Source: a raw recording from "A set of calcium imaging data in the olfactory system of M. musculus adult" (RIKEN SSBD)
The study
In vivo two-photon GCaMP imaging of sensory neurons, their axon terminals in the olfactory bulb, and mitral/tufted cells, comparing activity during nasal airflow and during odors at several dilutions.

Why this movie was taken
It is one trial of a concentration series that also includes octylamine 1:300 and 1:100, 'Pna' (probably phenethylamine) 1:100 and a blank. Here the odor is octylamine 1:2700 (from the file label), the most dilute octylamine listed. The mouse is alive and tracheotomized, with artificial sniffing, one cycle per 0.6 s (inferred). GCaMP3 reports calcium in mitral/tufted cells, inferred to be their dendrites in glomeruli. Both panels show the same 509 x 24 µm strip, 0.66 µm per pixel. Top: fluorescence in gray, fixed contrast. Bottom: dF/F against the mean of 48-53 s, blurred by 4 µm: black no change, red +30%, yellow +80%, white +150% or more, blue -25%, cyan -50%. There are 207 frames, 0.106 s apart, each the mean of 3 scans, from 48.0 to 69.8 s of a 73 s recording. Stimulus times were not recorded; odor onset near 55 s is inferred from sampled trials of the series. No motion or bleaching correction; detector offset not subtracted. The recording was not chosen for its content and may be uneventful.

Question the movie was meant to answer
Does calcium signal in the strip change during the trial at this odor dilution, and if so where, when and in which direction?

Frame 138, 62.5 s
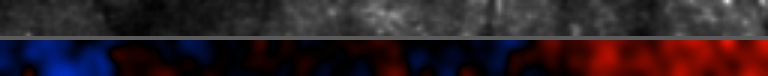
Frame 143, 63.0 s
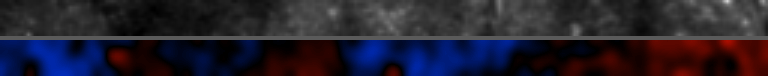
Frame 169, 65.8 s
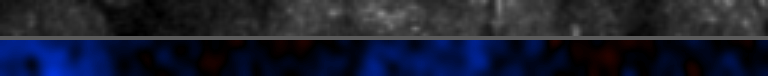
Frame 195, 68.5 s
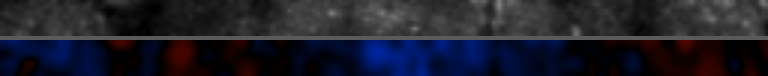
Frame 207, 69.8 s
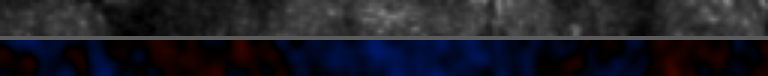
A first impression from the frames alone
Post-odor depression appears only in tufts that had both a clear airflow pulse before odor and odor excitation; it does not scale with odor response size. The late patch had the largest response (about 125%) and the leader reached about 75%, yet after odor both stay near baseline or only a few percent below. The core falls about 10% and the end beyond the large dim zone, excited only to about 50%, falls 10-14%. Before odor, those two depressed regions pulsed by 5-10% with the sniff while leader and late patch barely did. The end beyond the late patch pulsed too but was not strongly excited, and it keeps its pulse. This suggests (inference) that the undershoot is mainly loss of airflow-driven activity, in tufts whose receptor input or local circuit the odor depressed; regions without airflow drive have little to lose. The shrunken sniff pulses fit. Inhibition that scales with excitation, or calcium-driven afterhyperpolarization, fits less well. It rests on few regions in one trial, and focus drift is not excluded.

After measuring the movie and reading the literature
After odor, dimming follows lost sniff rhythm
In one mouse, some olfactory bulb regions lost more than half of their small air-puff rhythm for seconds after the odor octylamine, and every one of these also dimmed below its starting level, by an amount not predicted by how strongly the odor had excited it; why is untested.

Two things speak against the strong reading and come first. The blank trial, without odor, shows the same covariation between mean level and sniff pulse (rho -1.00 over 7 regions), so that correlation is not by itself a signature of odor. And the core runs the wrong way across concentrations: it loses more rhythm but sinks less. Airflow-off recordings, receptor-terminal imaging and a calcium-insensitive channel, which would decide the mechanism, do not exist here.

What is seen is this. Several glomerular regions pulse with each artificial sniff before odor. After octylamine 1:2700 the left end (pulse 9.5%, odor maximum +49%) falls 11% and the core (9.7%, +92%) falls 9%, whereas the late patch (2.7%, +121%) falls about 2%. The first reader's numbers hold. The word 'only' does not: at 1:300 and 1:100 the leader and the weakly excited dim zone also fall, by about 4 and 6-8%, and their smaller pulses mostly vanish.

Over the three octylamine trials, 10 of 21 region-trials lost more than half their pulse; all 10 sank at least 3%, against 0 of 11 others. None of 14 Pna and blank regions lost that much, although the blank's far end drifted down 5.4%. These are four regions in one mouse, with thresholds set after the fact. Odor peak does not predict the fall over the 21 (rho -0.01), though it does partly in the main trial (-0.50 over bins).

The left end is the most telling. At 1:100 it fires, then collapses during the odor to -11% with almost no rhythm; after all three concentrations it reaches a similar floor. Pna excites the dim zone to +51% without any sag. Both argue against afterhyperpolarization or inhibition that scales with excitation.

Mechanism is untested. If the indicator decays with about 0.3 s, losing a sniff-locked drive should cost roughly 0.8-1.6 times its pulse; 8 of 10 events fit, one is above and one below. That is compatible with silenced airflow drive, but inhibition lowering calcium and, through a nonlinear indicator, the pulses would look similar. Lingering odor may mask sag in sensitive glomeruli: the late patch gains a rhythm late after the stronger doses. Frame averaging cannot create the effect; slight focus change may add a few percent.

Airflow-dependent baseline (PMC13116878) and reduced peripheral input after odor (PMC4585128) are known. What may be new is their link after odor, in this one field. The probable source, Iwata et al. 2017, could not be read.

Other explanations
Tonic inhibition (lateral or feedback) lowers calcium and the nonlinear GCaMP3 then shows smaller pulses: predicts the same covariation, including the blank's; not separable here. For the direct account over this: the similar floor in the left end. About 25%.

General covariation of level and pulse (slow state or focus change scaling both), with octylamine merely making it bigger: for, blank rho -1.00 and blank far end -5.4%; against, 0 of 14 Pna and blank regions lost over half the pulse. As the cause of the graded relation it is live; as the cause of the large sags about 10%.

Excitation-scaled inhibition or calcium-driven afterhyperpolarization: against, octylamine rho with peak -0.01 over 21, late patch +115 to +138% with no sag of 3%, Pna dim zone +51% without sag; for, rho -0.50 with peak in the main trial. About 5%.

Focus drift or bleaching as main cause: sags are glomerulus-bounded and octylamine maps agree (r 0.54-0.91), but local pattern correlation falls to 0.89. About 5%.

Residual odor after offset: leader and side pulse more after 1:2700, late patch gains pulses and +6 to +9% late after 1:300 and 1:100. A likely modifier that could mask undershoot in sensitive glomeruli and perhaps explain the core.

Pulses as motion: stable glomerulus-specific phases, late patch nearly opposite (-103 to -139 degrees) argue against. Pulses as residual octylamine: the most responsive regions pulse least; another ambient odor is not excluded.

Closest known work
Nearest: PMC13116878 (passages opened). Basal glomerular calcium is partly airflow-driven; nostril plugging lowers it; it cites Iwata 2017 for airflow responses in about 50% of glomeruli in OSN axons and 80% in M/T dendrites. Same: losing airflow lowers baseline. Different: plugging, not odor. Left as new: the fall after an odor that goes with a lost sniff rhythm.

PMC4585128 (passages opened): after 30 s odor, GCaMP2 glomerular responses are reduced for minutes, attributed in its title to reduced peripheral input. Different: test-odor responses, no sniff-locked baseline in the passages read.

PMC6597857 (passages opened): inhalation-linked suppression is visible only when ongoing activity is high. Different: during inhalation, 0.25 Hz, somata.

PMC11908152 (passages opened): M/T glomeruli excited, suppressed or non-monotonic with concentration. Different: no post-odor pulse analysis in passages read.

PMC7378796 (passages opened): sniff locking in OSNs and M/T cells. PMC7335155: OSN antagonism. PMC8369031, PMC10957668: opened, nothing relevant under the words searched.

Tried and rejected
Strict 'only if pulse and excitation': rejected by leader and dim zone at 1:300 and 1:100. Pre-odor pulse as sufficient: rejected by the far end, which pulses 10% and keeps it in 3 of 3 octylamine trials. Odor peak as general predictor: rejected (rho -0.01 over 21), though -0.50 over bins in the main trial. Pulse-loss correlation as odor-specific evidence: rejected, the blank has it too. One fixed ratio: rejected, core 0.62 to 1.59. No-airflow floor: not testable.

Processing: each frame averages 3 scans (0.106 s), which lowers a 1.66 Hz pulse only to 0.95 of its size, equally before and after, so it cannot create pulse loss. The 4 um blur mixes only neighbours; my traces use the gray panel. Detector offset rescales sag and pulse alike, so the ratio is unaffected. Baseline is 48-53 s; drift by 53-55.5 s is at most 2.7%. The excerpt ends at 69.8 s, so full recovery is not seen. Shifts are at most about 1 enlarged pixel.

